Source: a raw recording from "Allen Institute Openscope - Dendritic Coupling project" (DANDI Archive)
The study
Two depths of a visual cortical area are imaged at once in awake, head-fixed mice free to run on a wheel, to ask whether coupling between apical dendrites and cell bodies depends on how well visual input matches predictions. Mice are habituated to Gabor-patch sequences and natural movies; later sessions violate the patterns.

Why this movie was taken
One of many recordings; this excerpt has regular sequences only. Male mouse 690226 (Cux2-CreERT2;Camk2a-tTA;Ai93, 149 days), lateromedial visual area. GCaMP6f in layer 2/3 pyramidal neurons brightens as calcium rises with activity. Left: nominal depth 40 µm, aimed at apical dendrites (may include upper somata). Right: 161 µm, aimed at cell bodies. Bright cells can ghost at the same spot in the other panel. Blank screen 0-9.8 s; then to 50.1 s, four 0.3 s Gabor images plus 0.3 s blank, every 1.5 s. Recorded running speed is 0 throughout. Two-photon, 9.5 Hz, three raw frames averaged (about 0.31 s per shown frame, so single images are barely resolved). Motion-corrected and denoised by the authors; fixed contrast set separately per panel, gamma 0.7. Scale not recorded; orientation may be rotated or mirrored.

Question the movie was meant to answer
How does activity at each depth behave during a blank screen and regular sequences, and are the two depths related?

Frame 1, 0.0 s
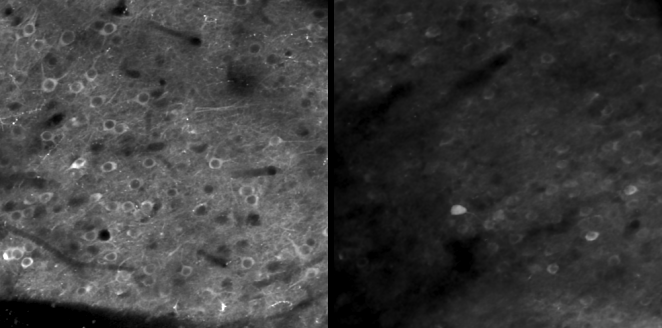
Layer 2/3 pyramidal neurons of the mouse lateromedial visual area face a blank screen, with the animal stationary; most look quiet, but a few may already carry raised calcium. These cells receive feedforward visual input largely on basal and proximal dendrites, while their apical tufts in layer 1 collect feedback from other areas. Spikes can travel back into the tuft, and dendritic calcium events can in turn influence the soma. GCaMP6f reports both as calcium rises, with spikes seen only indirectly and decays lasting hundreds of milliseconds.

The shallow plane holds fine processes and bright puncta in dense neuropil, but also many ring-shaped somata whose nuclei exclude the indicator, so it samples upper layer 2 as well as dendrites, and its signals cannot all be called apical. Unlabelled blood vessels cut dark gaps through both planes. At depth, most somata are faint rings; a few stand out, including one filled through its nucleus with a thin process leaving it. That cell may be highly active, but nuclear filling also suggests heavy indicator expression or poor health.

One frame shows brightness but no change, so resting and active cells cannot be told apart, and the panels' brightness cannot be compared. The coming contrast is spontaneous activity against responses to regular Gabor sequences, and whether the depths rise together; shared timing alone would not prove coupling within single neurons.

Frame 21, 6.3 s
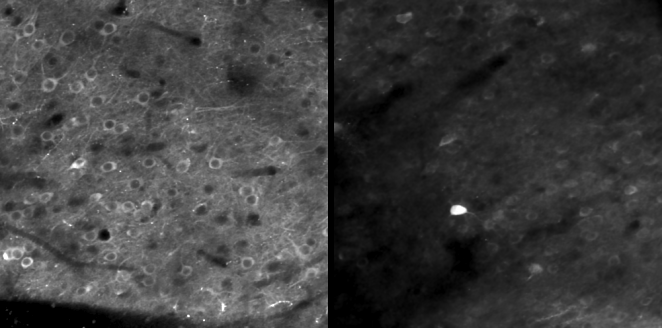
Spontaneous firing moves sparsely through the layer 2/3 population while the screen is blank and the mouse is still. At depth, different neurons take turns: two somata bright at the start fade by about 2 s, another brightens briefly near 0.9 s, one stays raised from about 1.9 to 5 s in several steps, and more brighten at 5.7 and 6.3 s. Around 4.7 to 5.0 s three widely spaced deep somata and a shallow layer 2 neuron with its dendrites rise within a frame of each other. This is a small burst of shared activity, not a population-wide wave; ongoing cortical input or chance could align them.

The nucleus-filled neuron brightens within the first second, with its dendrites filling again at 1.3 s. Its soma then loses about a third of its signal by 4 s and recovers by 6 s, so its calcium is dynamic, though heavy indicator expression or slow clearance remain possible.

In the shallow plane most somata stay steady, but a few layer 2 neurons fire, one with dendrites at 6.0 to 6.3 s, and a branched dendrite lights up from 1.3 to 1.9 s. Beaded fibres brighten from 1.9 s and fade over the next seconds; they resemble axonal boutons, so they may not be dendritic. A cluster of processes at the tissue edge flares at 0.6 to 0.9 s and again, more weakly, at 6.0 to 6.3 s. No consistent pairing between depths is evident.

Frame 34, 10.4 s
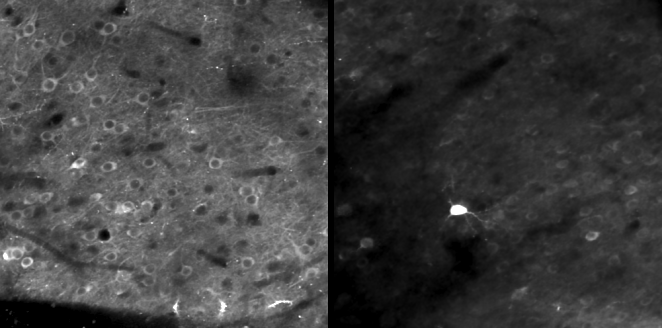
The nucleus-filled neuron fires in discrete episodes and clears calcium between them. Several dendrites around its soma light up together at 7.6 to 7.9 s, fade by 9.1 s, and light up again from 10.1 s, most strongly at 10.4 s. Its soma steps up with each episode, but declines only slowly in between, while the dendrites return to rest within about a second. Such simultaneous filling probably reflects a spike burst invading the proximal dendrites, whose thin processes clear calcium faster than the soma. The brightest part of the soma is clipped on display, so its rises are underestimated. This weakens the case for a dying cell, though heavy indicator expression remains likely.

The Gabor sequence has just begun, but the 7.6 s episode occurred on the blank screen, so the second cannot yet be called visual. Other deep cells still take turns: a soma near this neuron at 8.2 s, another from 9.8 to 10.4 s.

The shallow process cluster, quiet from 6.9 to 9.8 s, flares strongly alongside the neuron from 10.1 s, together with a shallow layer 2 soma, yet not at 7.6 s. Shared drive or chance therefore explains the match as readily as direct coupling.

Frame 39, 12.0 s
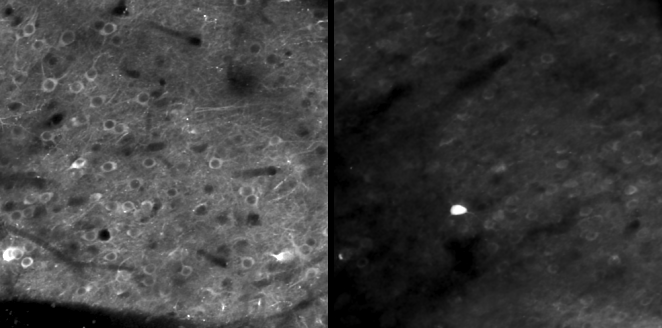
Several layer 2 neurons in the shallow plane fire together during the second Gabor sequence. The most conspicuous has a soma and tapering process that are barely raised at 11.7 s and stand out strongly by 12.0 s, a rise fast enough to suggest a spike burst opening voltage-gated calcium channels. Some distance away, toward a vessel, a second cell rises in the same frame: a hazy, probably slightly out-of-focus soma with dendrites radiating from it, so these processes probably belong to another neuron. A third soma, with dendrites, is raised from 11.7 s, and a cell in the corner cluster climbs from 11.7 s. At depth, one small soma rises with them, peaking at 12.0 s. The grouping suggests shared drive, visual or internal; one occurrence cannot say which.

The nucleus-filled neuron's dendrites lose most of their calcium by 10.7 to 11.0 s and stay dim. The deep soma active at 10.4 s also fades, and the shallow process cluster remains bright until 11.3 s before dropping by 11.7 s. None of the three flares again at the matching point of the second sequence, which argues against reliable, image-locked responses, though one repeat proves little.

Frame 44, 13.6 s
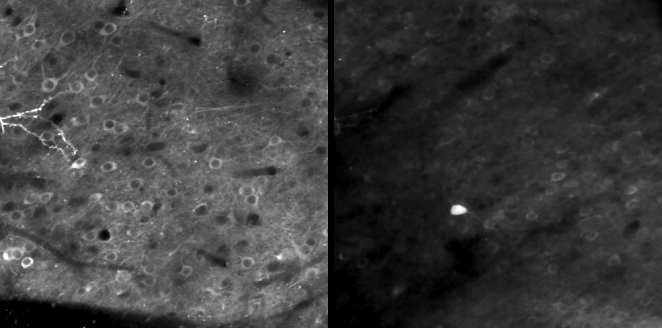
A branching, probably spiny dendrite in the shallow plane undergoes a large calcium event that spreads across its whole visible arbor. Its branches, only faintly raised at 13.2 s, are intensely bright along their length at 13.6 s, converging on a trunk outside the field. Such branch-wide filling argues against isolated synaptic input; more likely a spike burst invaded the dendrite, a regenerative dendritic spike opened calcium channels, or both occurred. The parent soma is unseen, so the origin cannot be settled. One branch ends near an already bright soma that does not rise with it, so that soma is probably unrelated. The faint matching trace at depth is likely crosstalk.

This arbor stayed dim at the matching point of the second sequence, so the event is not reliably image-locked. The layer 2 neuron active at 12.0 s peaks at 12.3 s, holds about 60% of that level until 13.2 s and then falls, so further spikes probably replenished its calcium. A different deep soma peaks near 13.2 s and another brightens at 13.6 s, again without a population-wide response.

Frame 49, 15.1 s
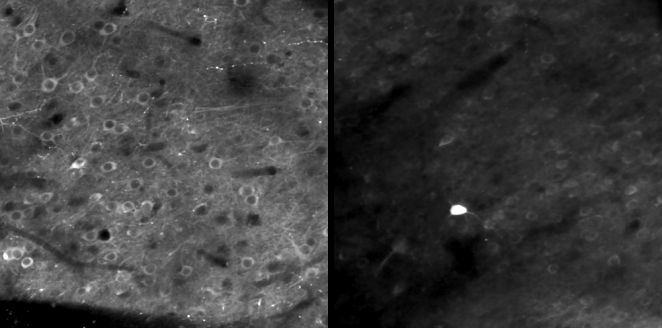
The branching dendrite clears its calcium within about a second, as expected when pumps and exchangers restore rest after one brief event. Its arbor stays intensely bright at 13.9 s, dims by 14.2 s and is faint by 14.8 s. Thin outer branches fade first and proximal ones linger, probably because thin processes have more membrane per volume, though the proximal branches may also have started higher. The matching deep trace fades with it, supporting crosstalk.

The nucleus-filled neuron's soma steps up from 13.6 to 14.2 s and its dendrites refill, peaking at 14.2 s, with only a slight further rise by 15.1 s. This modest spike burst overlaps the decay of the arbor's event, but the neuron's earlier episodes came without it, so shared drive or chance could explain the match.

Around 14.8 s, activity moves to other cells. Two deep somata brighten, each with a process. In the shallow plane, two lines of beads light up, probably boutons of one or two firing axons rather than dendrites.

The nucleus-filled neuron skipped the second sequence and fired late in the third, so neither image-locking nor coupling between depths is established.

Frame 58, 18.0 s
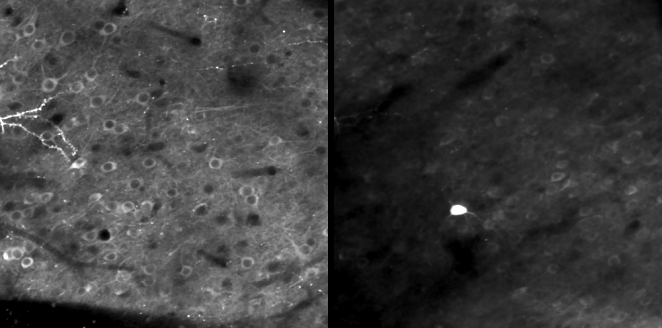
The branching dendrite in the shallow plane undergoes a second arbor-wide calcium event, about four seconds after the first. It is near rest at 17.0 s, clearly raised by 17.3 s, and by 17.6 to 18.0 s its branches and their probable spines are intensely bright. The same branches fill again, suggesting that a spike burst, a dendritic spike or both recruited the arbor as a unit. The adjacent bright soma again does not follow, and a faint matching deep trace returns, supporting crosstalk.

At depth, the nucleus-filled neuron's dendrites refill at 17.3 to 17.6 s and a soma farther off brightens in the same frames, so both start with the arbor. The cells are far apart laterally, so a shared input is likelier than one neuron, and chance remains possible.

Both arbor events begin in the first half of a sequence, the third and sixth, but the arbor skipped the fourth and fifth. Visual input may bias the timing, though two events could coincide by chance.

Before this, two deep somata rise together, peaking near 17.0 s, and fade. The beaded lines light up as one nearly continuous path at 16.1 to 16.4 s, favouring a single axon, then dim.

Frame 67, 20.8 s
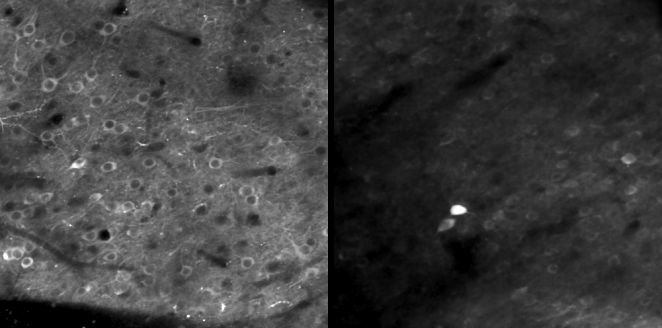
The branching dendrite in the shallow plane clears its second event, then undergoes a third, weaker one. Its arbor fades by 18.9 s, begins to refill at 19.5 s, peaks near 20.2 s and is faint again by 20.8 s. Both main branches and the outer, probably spiny ones refill together, so a shorter spike burst or weaker dendritic spike is more likely than local synaptic input. This rise starts near the middle of the seventh sequence and peaks at its end, later than the previous event, which weakens the suggestion of a visually biased time. The adjacent bright soma again stays steady.

At depth, the nucleus-filled neuron's dendrites flare at 18.9 to 19.2 s, a spike burst that comes before the arbor's rise and has faded as it begins. A soma above it brightens at 19.9 to 20.2 s. A neighbour touching or nearly touching the nucleus-filled neuron starts at 20.2 s, peaks at 20.5 s and is already declining at 20.8 s, when another, distant soma rises. The nucleus-filled neuron's own dendrites stay dim meanwhile, so the two neighbours are not firing together. These deep cells peak in different frames, and the neighbour grows as the arbor fades, giving no clear link between depths.

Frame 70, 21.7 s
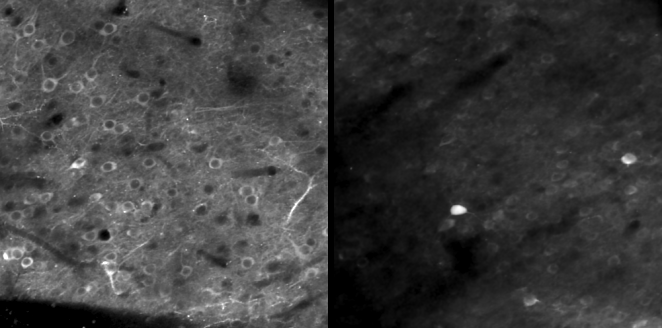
Two shallow structures now show calcium rises together. A layer 2 cell near the tissue edge, with a thick tapering process, is near rest at 21.1 s, raised at 21.4 s and brighter by 21.7 s, probably a spike burst that fills soma and proximal dendrite. A fine oblique process nearby rises with it and may be its own. Across the field, a different dendrite from the earlier branching one brightens along its thick shaft and thinner branches, suggesting a back-propagated burst or regenerative dendritic spike. Both rises fall late in the eighth sequence; shared drive or chance could align them.

At depth, activity passes from the nucleus-filled neuron's neighbour, which fades by 21.4 s, to the distant soma, which peaks around 21.1 to 21.4 s with dendrites briefly visible at 21.1 s. That soma leads the new dendrite by roughly 0.3 to 0.6 s, far too long for back-propagation of the same spikes. Another deep soma joins at 21.7 s, but no continuity between depths is visible.

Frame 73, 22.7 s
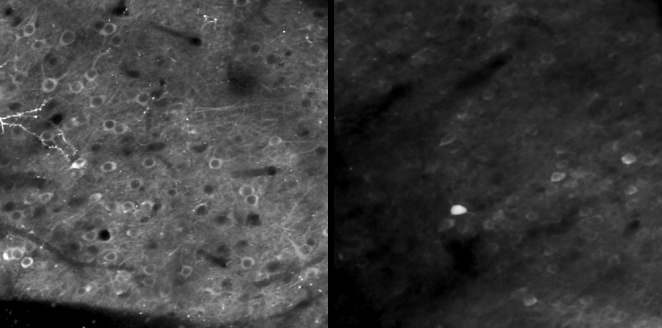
The branching dendrite in the shallow plane undergoes a fourth arbor-wide calcium event, as the two structures that rose together clear theirs. Its branches are near rest at 22.1 s, intensely bright with their probable spines by 22.4 s, and still bright at 22.7 s. Filling of both main branches within one frame again favours a spike burst, a dendritic spike or both, and the adjacent bright soma still does not follow. Three of the four events now begin within about the first 0.8 s of a sequence. This revives the possibility of a visual bias, but most sequences bring no such event, so any drive is unreliable.

The layer 2 cell near the tissue edge and the dendrite across the field lose nearly half their signal by 22.1 s; by 22.4 s the dendrite is nearly at rest while the soma still holds about a quarter, consistent with brief bursts and faster clearance in the thinner process. At depth, the soma that joined at 21.7 s climbs to a peak at 22.1 s and then fades, while a different one is clearly raised only at 22.7 s, after the arbor. Activity keeps changing cells, with no evident link between depths.

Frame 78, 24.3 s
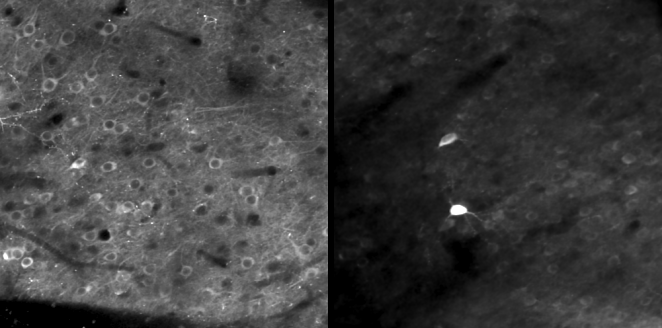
The nucleus-filled neuron begins another firing episode at depth, and its soma can now be followed too. Soma and dendrites are relatively low at 22.7 to 23.0 s, rise together by 23.3 s and stay high through 24.3 s, with more thin dendrites visible. This probably reflects a spike train that keeps replenishing dendritic calcium, and the dip beforehand further weakens the case for failed clearance. A second soma above it starts earlier: raised at 23.0 s, it climbs until 24.0 s, probably summing calcium from successive spikes, while its nucleus still excludes the indicator. The deep somata raised at 22.7 s peak at 23.0 s and then fade, so there is still no population-wide response.

The branching dendrite in the shallow plane does not just hold its level: after a plateau at 22.4 to 23.0 s it jumps to a second, higher peak at 23.3 s, then dims and is faint by 24.0 s. This suggests two successive spike bursts or dendritic spikes. The second coincides with the nucleus-filled neuron's onset, though the first did not, and both deep cells stay active as the arbor clears calcium, so occasional shared drive is likelier than tight coupling.

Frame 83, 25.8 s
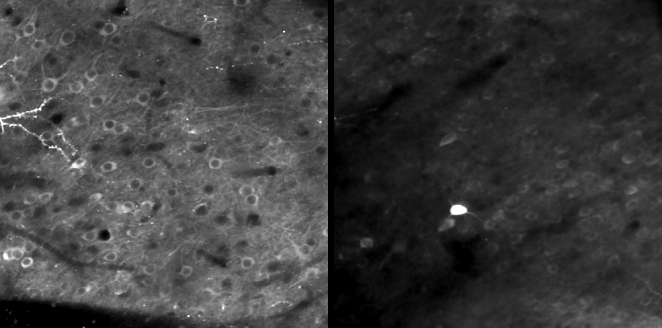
The branching dendrite in the shallow plane begins a fifth arbor-wide calcium event, this time climbing over several frames. Its branches are slightly raised at 24.9 s, clearer at 25.2 and 25.5 s, and intensely bright with their probable spines by 25.8 s. This ramp suggests calcium summing over successive spikes or dendritic events rather than a single burst. The rise spans most of the eleventh sequence, so its timing adds little evidence for image-locking; the adjacent bright soma again stays steady.

At depth, the nucleus-filled neuron's dendrites peak around 24.6 to 24.9 s and fade by 25.5 s. A shallow patch at the same spot rises and falls with it, so that patch is probably crosstalk, not a coupled layer 2 cell. The soma above it also fades, while its close neighbour and a distant soma brighten by 25.5 s. Near the opposite edge, a deep process flashes at 25.2 s and fades. Deep cells thus both rise and fall as the arbor fills, giving no consistent pairing.

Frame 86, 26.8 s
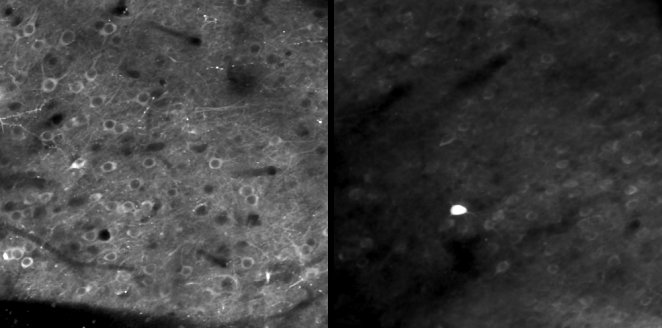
The branching dendrite in the shallow plane ends its fifth event and clears calcium within about a second, suggesting that the spiking or dendritic events behind the ramp stopped near 25.8 s. Its arbor is still bright at 26.2 s, dims sharply by 26.5 s and is faint by 26.8 s. The thin outer branches again fade ahead of those near the trunk, while the adjacent bright soma holds its signal.

At depth, the nucleus-filled neuron's close neighbour and the distant soma also fade, so both overlapped this event. However, the neighbour grew as the arbor faded near 20.8 s, so the pairing is not consistent. A different deep soma flashes at 26.2 s, and another, beyond the nucleus-filled neuron, brightens by 26.5 to 26.8 s.

As the twelfth sequence begins, a group of dendrites near the shallow tissue edge fills: a thick tapering segment, a curved process and finer branches rise together from 26.5 s and are strong by 26.8 s, probably proximal dendrites of one bursting neuron, or of several, crossing the plane. A short line of beads, probably axonal boutons, lights up at 26.8 s. Activity again passes to other cells without a population-wide response.

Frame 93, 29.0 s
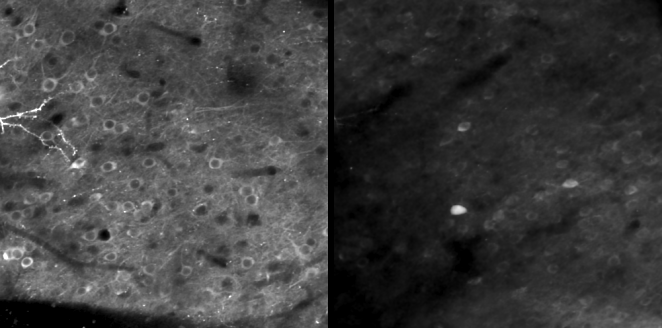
The branching dendrite in the shallow plane undergoes a sixth arbor-wide calcium event. Its branches and probable spines are dim at 28.7 s and intensely bright by 29.0 s, so a burst or dendritic spike again recruits the arbor as a unit, without the previous event's ramp. The adjacent bright soma still does not follow. This onset comes around the end of the thirteenth sequence, not early in it, which weakens the case for a visually biased time.

At depth, the nucleus-filled neuron's soma dims steadily over about two seconds and its process fades, as expected if firing pauses and calcium, or indicator-bound calcium, leaves a large, heavily labelled volume slowly. A soma above it climbs from 27.1 to 28.7 s, before the arbor, while a distant soma brightens with it at 29.0 s; one match cannot separate shared drive from chance.

Earlier, a layer 2 neuron near the tissue edge, its soma and radiating dendrites together, flares at 27.1 s. At 27.4 s a mid-field layer 2 soma with a process and a separate branched dendrite flare briefly too. Beaded lines, probably axons, also take turns.

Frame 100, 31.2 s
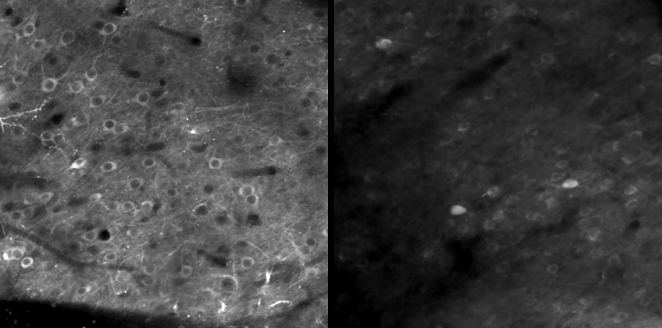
A layer 2 neuron in the shallow plane fires briefly while the branching dendrite is quiet. Its ring-shaped soma is raised at 30.3 s, peaks at 30.6 s with thin dendrites visible around it, and fades through 31.2 s, consistent with a short spike burst. The soma touching it stays steady, so the two do not fire together. The branching dendrite's sixth event ends between 29.3 and 29.6 s; a weaker refilling at 30.9 s is already declining by 31.2 s, suggesting a brief burst.

As the fifteenth sequence begins, activity widens at both depths. The curved process and tapered segments near the shallow tissue edge that filled at 26.8 s light up again at 30.9 s, and by 31.2 s the recurrent edge cluster, other somata and the surrounding neuropil have joined. They may include dendrites of one neuron crossing the plane, but this many structures must belong to several.

At depth, a soma that began rising at 30.3 s climbs further, and by 31.2 s at least four others brighten, among them the distant soma and a cell near the nucleus-filled neuron with a short process, while the nucleus-filled soma keeps dimming. The active areas differ between planes, so crosstalk cannot explain this; shared drive is likely, its source unknown.

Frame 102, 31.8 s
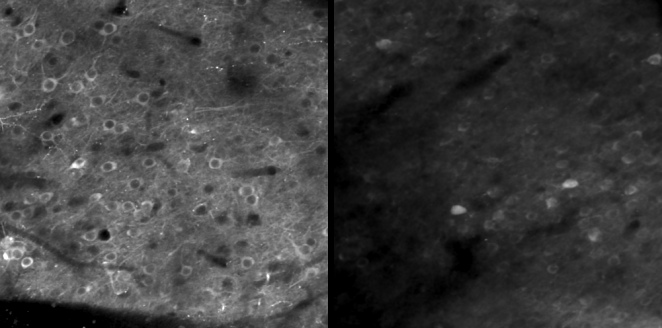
A broad but brief co-activation peaks at both depths at 31.5 s and is largely over by 31.8 s. In the shallow plane, the active area reaches about three times its usual extent: a layer 2 neuron near the tissue edge, probably the cell active at 21.7 s, is low at 31.2 s, bright at 31.5 s and about half as strong by 31.8 s, with its fine oblique process following. In the corner cluster, one cell and its radiating processes flare at 31.5 s while its ring-shaped neighbour holds steady. The edge dendrites are still bright, and the neuropil toward that edge is raised by roughly a tenth.

At depth, the distant soma peaks at 31.5 s and is still raised at 31.8 s, a soma at the far edge and several mid-field cells rise with it, and the neuropil around them brightens. Another soma rises through 31.8 s, and the cell with a short process fades. The branching dendrite finishes its weak refilling meanwhile.

The brightest regions lie in different parts of the two planes and many identified cells stay quiet, so this is neither crosstalk nor a whole-population wave. A brief common input or an internal state change probably recruited many neurons together. It falls within one sequence, and the fourteen earlier ones brought nothing comparable, so it is not a regular visual response.

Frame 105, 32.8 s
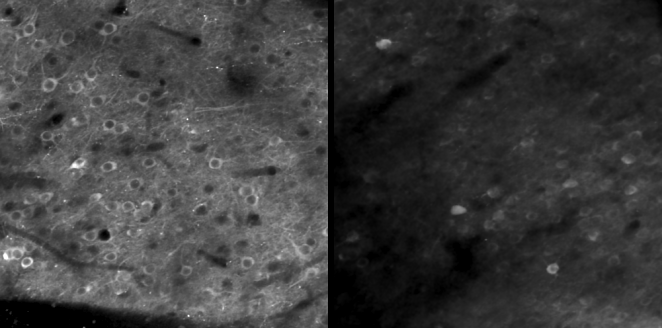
A deep layer 2/3 neuron fires a spike burst while the shallow plane quiets. Its ring-shaped soma, faint at 31.8 s, is bright by 32.1 s with short dendrites radiating from it, brightens further by 32.5 s and has lost over a quarter of the rise by 32.8 s. The jump followed by a smaller gain suggests a few spikes whose calcium sums in the soma and invades the proximal dendrites. Its nucleus still excludes the indicator, as in a healthy cell.

Other deep cells take turns around it: a soma near the field edge peaks at 32.1 s, one far across the field at 32.5 s with short processes, and another with a process rises only at 32.8 s. The elongated soma and its neighbour, bright at 31.8 s, fade by 32.5 s.

In the shallow plane, the edge and corner processes clear calcium, and the branching dendrite has no new event. Deep firing thus proceeds without an evident shallow counterpart, weighing against consistent coupling, although those cells' own tufts may lie outside the plane. The burst begins around the end of the fifteenth sequence, giving no clear sign of image-locking.

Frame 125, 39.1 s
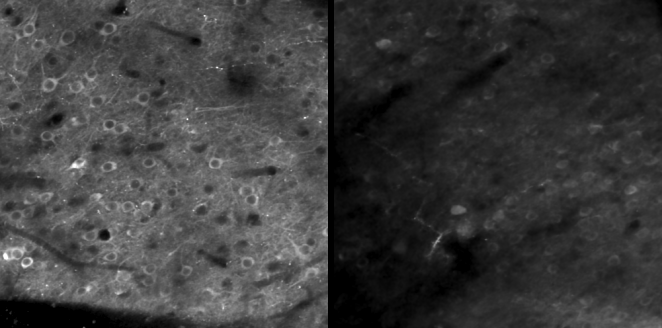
A spiny dendrite in the deep plane, beside a vessel and near the nucleus-filled neuron, undergoes calcium events of growing size. A short thick stretch lights up at 33.4 s and again, with a thin branch, at 35.3 to 35.6 s, clearing each time within one to two seconds. It is near rest at 38.1 s, refills from 38.8 s, and by 39.1 s the thick segment, with probable spines, and thinner branches running far from it are all lit, about twice as strongly as before. Such spread favours a spike burst or regenerative dendritic spike over local synaptic input; the earlier events may be smaller versions. A hazy soma just below the nucleus-filled neuron rises with the second and third events, and one branch reaches toward it, so it is probably the parent.

Other deep somata still take turns: the elongated soma fires again at 38.1 s after dimming, its neighbour peaks at 35.0 s, a cell by another vessel near 38.5 s, and a hazy soma with a process at 37.2 to 37.5 s.

In the shallow plane, the edge cluster and beaded lines, probably axons, flare together at 35.3 to 35.6 s, alongside the deep dendrite's second event. At 39.1 s the shallow plane is unusually quiet and no arbor joins the largest one, so this gives no sign of consistent coupling, though its apical tuft may lie elsewhere.

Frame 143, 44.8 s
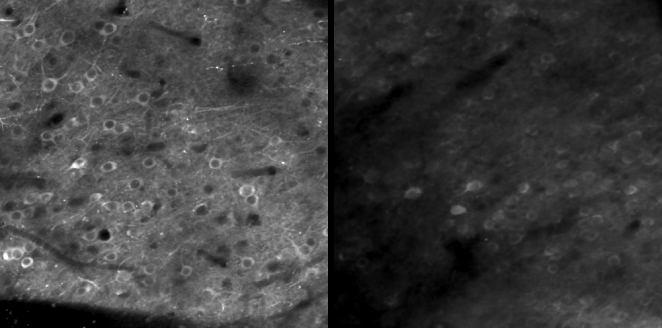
Deep layer 2/3 neurons keep taking turns while the spiny dendrite beside the vessel recovers. By 40.0 s its long branches are dark and only the thick segment still glows; by 41.0 s that is nearly at rest, as expected after one brief event. The hazy soma below the nucleus-filled neuron fades more slowly, over several seconds. That fits a parent cell whose larger volume clears calcium more slowly, but does not prove the link.

Other deep cells fire at different times: one by a vessel peaks at 39.7 s, another by the lower vessel near 41.0 s, and a third fires twice, near 40.7 and more strongly at 42.2 s. A soma is raised from 43.8 s, and by 44.8 s others join it, one with a tapering process, probably a proximal dendrite filled by a spike burst. The nucleus-filled soma stays low, with no visible dendritic filling, so it is firing little if at all.

In the shallow plane, probable axons flare at 41.9 s, and the tissue-edge cluster at 43.2 to 43.8 s. The branching dendrite, silent since 31 s, refills weakly at 43.2 to 43.5 s, at about a fifth of its large events, suggesting a few spikes. A ring-shaped layer 2 soma, probably the one active at 30.6 s, brightens at 44.8 s alongside the deep cells. This single overlap cannot separate coupling from shared drive or chance.

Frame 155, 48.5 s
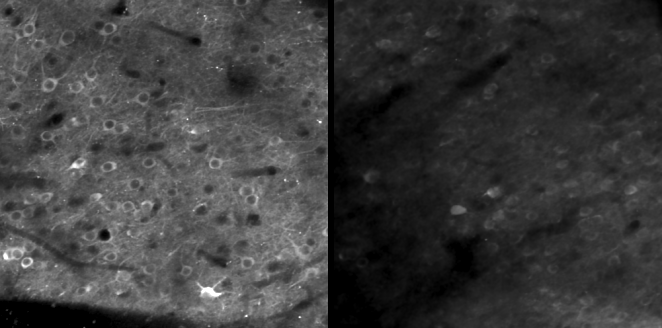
A layer 2 neuron near the tissue edge fires in the shallow plane, probably a strong spike burst: barely raised at 47.9 to 48.2 s, its soma and several radiating dendrites are intensely bright by 48.5 s. Seeing the dendrites joined to their soma fits spikes invading them, though a dendritic contribution cannot be excluded. The recurrent cluster of separate segments along the same edge flares at 45.4 to 45.7 s, two seconds after its previous flare, and fades by 46.3 s. Its segments have risen and fallen together each time, so they may be parts of one neuron dipping through the plane, but not of this cell, which stays dark with them.

The deep somata raised at 44.8 s lose most of their calcium by 45.4 s. A deep soma at the field's edge then peaks twice, at 46.3 and 47.3 s, with short dendrites, suggesting two bursts. A shallow mid-field soma brightens at 46.6 s with long dendrites reaching across the field, and both are largely down by 48.5 s. They are laterally far apart, so shared drive or chance is likelier than coupling within one neuron. Their calcium stays raised across two sequences, without clear image-locking. Another deep soma, beside the upper vessel, fires briefly at 47.9 s, and one with a tapering process follows at 48.5 s.

